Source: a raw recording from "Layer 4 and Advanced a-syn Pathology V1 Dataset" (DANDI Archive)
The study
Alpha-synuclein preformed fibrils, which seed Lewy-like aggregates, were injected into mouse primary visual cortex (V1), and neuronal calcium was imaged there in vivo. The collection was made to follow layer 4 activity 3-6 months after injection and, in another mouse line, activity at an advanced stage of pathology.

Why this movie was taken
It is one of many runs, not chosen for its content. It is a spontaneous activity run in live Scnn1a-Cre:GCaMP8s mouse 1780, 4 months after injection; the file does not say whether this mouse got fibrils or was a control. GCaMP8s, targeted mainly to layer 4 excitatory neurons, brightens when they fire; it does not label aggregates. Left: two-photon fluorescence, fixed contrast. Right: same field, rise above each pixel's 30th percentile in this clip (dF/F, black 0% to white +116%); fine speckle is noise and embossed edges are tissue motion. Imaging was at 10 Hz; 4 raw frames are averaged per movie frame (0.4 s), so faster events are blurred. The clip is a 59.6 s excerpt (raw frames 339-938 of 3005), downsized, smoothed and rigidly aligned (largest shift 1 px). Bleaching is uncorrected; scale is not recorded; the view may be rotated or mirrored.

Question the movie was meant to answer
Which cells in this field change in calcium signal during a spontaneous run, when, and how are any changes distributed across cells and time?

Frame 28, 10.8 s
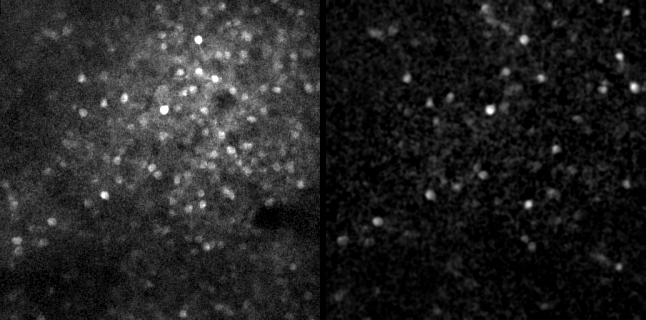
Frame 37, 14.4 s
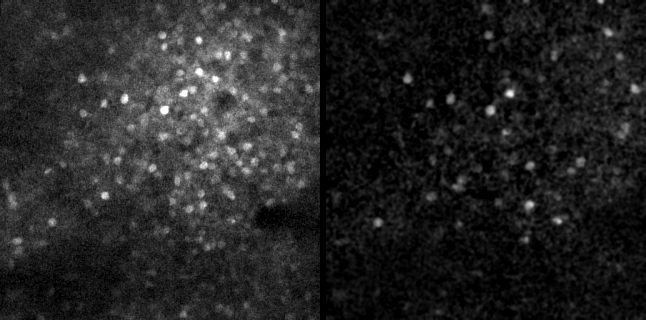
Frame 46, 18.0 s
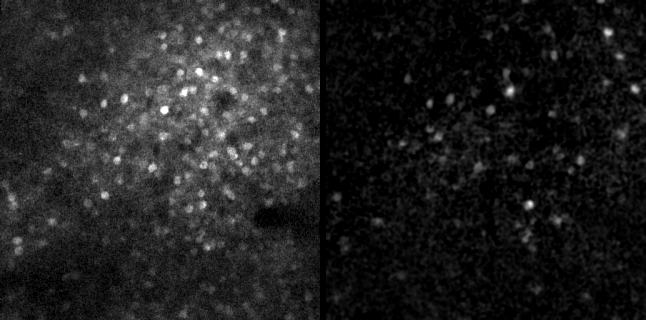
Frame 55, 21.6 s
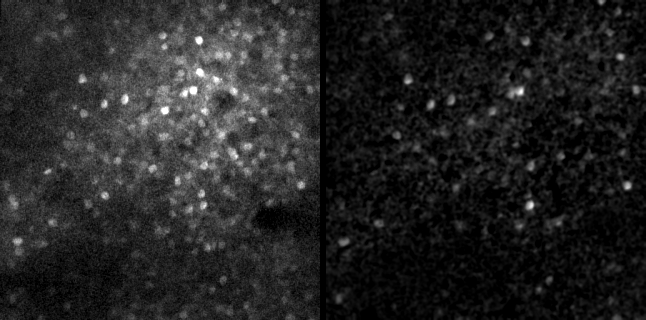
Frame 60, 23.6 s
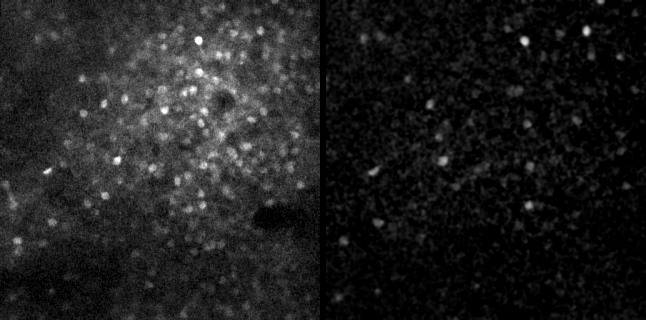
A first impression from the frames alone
The two loose groupings about 41 s apart appear to recruit the same three neurons. Seen: matched by position, the flank-side crowd neuron and the lower-flank neuron that strengthen around 9.6-10.0 s are the same two that reach high signal together at 50.8 s. The 'upper-margin' neuron of 9.6 s lies where the later 'upper-crowd' neuron lies; it is weak at 50.8 s and strong by 51.6-52.4 s. The notes treated the two groupings as separate, unrelated events. The three cells are far apart with quiet cells between them, so neuropil bleed between them is unlikely. The recurrence also spans the 24 s field-wide change, when most of the active set was exchanged. Inference: they may be a small ensemble sharing thalamic or recurrent drive, switched on occasionally. Against this, membership is partial (other 9.6 s members do not clearly return), the lower-flank cell is also active alone near the start, the upper-crowd cell has other bouts near 22 and 47 s, and I found the match after looking through many cells.

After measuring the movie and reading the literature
Three neurons switch on together twice, possibly chance
Three widely spaced neurons in a mouse's visual cortex brightened at nearly the same time twice, 41 seconds apart, but one minute of film cannot show whether they form a linked group, share a passing whole-area drive, or coincided by chance.

Three neurons, widely spread across the field, do brighten at nearly the same time twice. I re-measured them after alignment and local background subtraction, then let a blind census of 334 cell-sized regions choose. In the unclipped dF/F panel, 3 of 334 stepped up in both windows at every threshold tried, and they are the three the first reader named. The centres of the rise agree within about one pixel, so these are the same somata. Background regions almost never gave such steps. Frame similarity outside the stepping cells is ordinary in the first episode and mildly low in the second, with no excess of sudden drops, so a focus jump is unlikely but not excluded.

The first start is tight, within about 0.4 s. The second is spread over about 1.6 s: lower-flank cell first, flank-side cell at 50.8 s, upper cell at 51.6 s. Display clipping hid the upper cell's second rise in my first analysis. Four-frame averaging blurs order but cannot make steps that last seconds.

Whether the trio is an ensemble is not settled. The deciding test, joint onsets in the raw frames outside this clip, cannot be run here, and the cells could not be re-found in the mouse's two other runs opened. With onset counts per cell and per frame kept, the two windows share three cells where one is expected (p=0.05, chosen after looking), but 86% of randomised sets reach three somewhere in the minute. None of four other movies exceeds that null. So chance, helped by a field-wide rise at 9-10 s, is enough for the trio.

The flank-side and lower-flank pair is more suggestive: the highest change correlation of 6,858 distant pairs, 0.65, with p=0.010 after searching all pairs, and not explained by the neuropil mean. But this rests on the two episodes that drew attention. Without them it is 0.17 (p=0.068) in the unclipped panel and 0.30 in the clipped one, with no further large joint start, and five other distant pairs also start together twice. The upper cell is not firmly tied to either.

Seen: joint brightening, twice, in three cells. Untested: its cause. No behaviour, stimulus timing or treatment is stored, so wiring, arousal and visual drive cannot be separated, and nothing here bears on alpha-synuclein. Recurring co-active groups in spontaneous activity are already described for layer 2/3 of visual cortex (PMC8376248); what would be new is a case in mainly layer 4 cells, and that needs the full run.

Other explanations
(1) A functional pair or small group, FC-LF at its core, through shared thalamic or recurrent drive: about 30%. For: family-wise p=0.010 for FC-LF. Against: circular shifts ignore field-wide co-activity; holdout weak; 0 replicates; UC and LK are not firmly tied to it (FC-UC rank 49, LF-UC 106, LF-LK 60, FC-LK 338 of 6,858). Outside the episodes the strongest tie is UC-LK (0.48), a different pair.
(2) Shared arousal, movement or visual drive without special wiring: included in the main explanation and not separable from (1), since no behaviour is stored. For: field rise at 9.2-10.4 s. Against: FC and LF changes correlate only 0.06 and 0.14 with the neuropil mean.
(3) Focus or tissue motion: about 5%. Frame correlation is lowest of the clip at frame 128 and second lowest at 25 (0.898, 0.908). With stepping cells masked it is unremarkable at 25 (26th percentile) but still low at 128 (7.5th); drops are not raised, sharpness 0.97-1.03.
(4) Different somata at the two times: under 2%.
(5) Neuropil bleed: under 2% (78-181 px apart, local background subtracted).
(6) Effect of fibrils: untested; the mouse's treatment is not stated.

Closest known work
Nearest: PMC8376248 (Long-term stability of cortical ensembles; passages opened). Same: recurring co-active groups in spontaneous activity of awake mouse visual cortex, about 4.6 per session, tested against shuffles, with membership that partly changes. Differs: layer 2/3, GCaMP6, multiplane, many repeats, no fibrils. What is left as new is only a candidate case in Scnn1a-targeted, mainly layer 4 cells, seen twice and unreplicated.
PMC8643497 (Cortical circuit dysfunction in alpha-synucleinopathy; passages opened): fibril-seeded mice, layer 2/3 somatosensory cortex; pairwise correlation raised during whisking, unchanged when stationary. Differs: area, layer, striatal seeding at 9 months, a group comparison.
PMC9197391 (ensemble formation in slices; abstract only, not opened): says ensembles occur in spontaneous and evoked cortical activity.
PMC5030095 (behavioural state in V1 layers 2/3 and 4; abstract opening only, not opened): state modulation of V1, relevant to the shared-state rival.

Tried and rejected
- Left-panel trace for UC: suggested no second start (step z 1.6) because its pixels were clipped; replaced by the dF/F panel.
- Left-panel overlap of the two windows at z>=4: 6 shared cells of 33 and 26, p=0.29, so no overall overlap of the two groups.
- The 4-of-4 LF onset match with FC (frames 25/24, 98/97, 117/118, 127/127) as proof: rejected, because the middle two are below 25% dF/F in the unclipped panel, and its p depends on bin phase (0.000 to 0.125).
- Overlap by independent draw from all 334 regions: p=0.0003-0.034, but 0.084-0.475 among active cells only; not used as support.
- Correlation at the matched places in the 5-month run (FC-LF 0.31): discarded, no soma there.
- LK as a core member: dropped after a check.
- Processing as cause: 4-frame averaging can hide order within 0.4 s but cannot create steps lasting seconds; display clipping distorts amplitude and hid UC's second rise; the dF/F panel is itself clipped at 0 and 116% and its baseline is set within the excerpt, so small rises can be lost; the excerpt limits the count to two episodes. Alignment moved frames by at most about 0.5 px here. No repeated frames. Bleaching cannot make sudden rises.

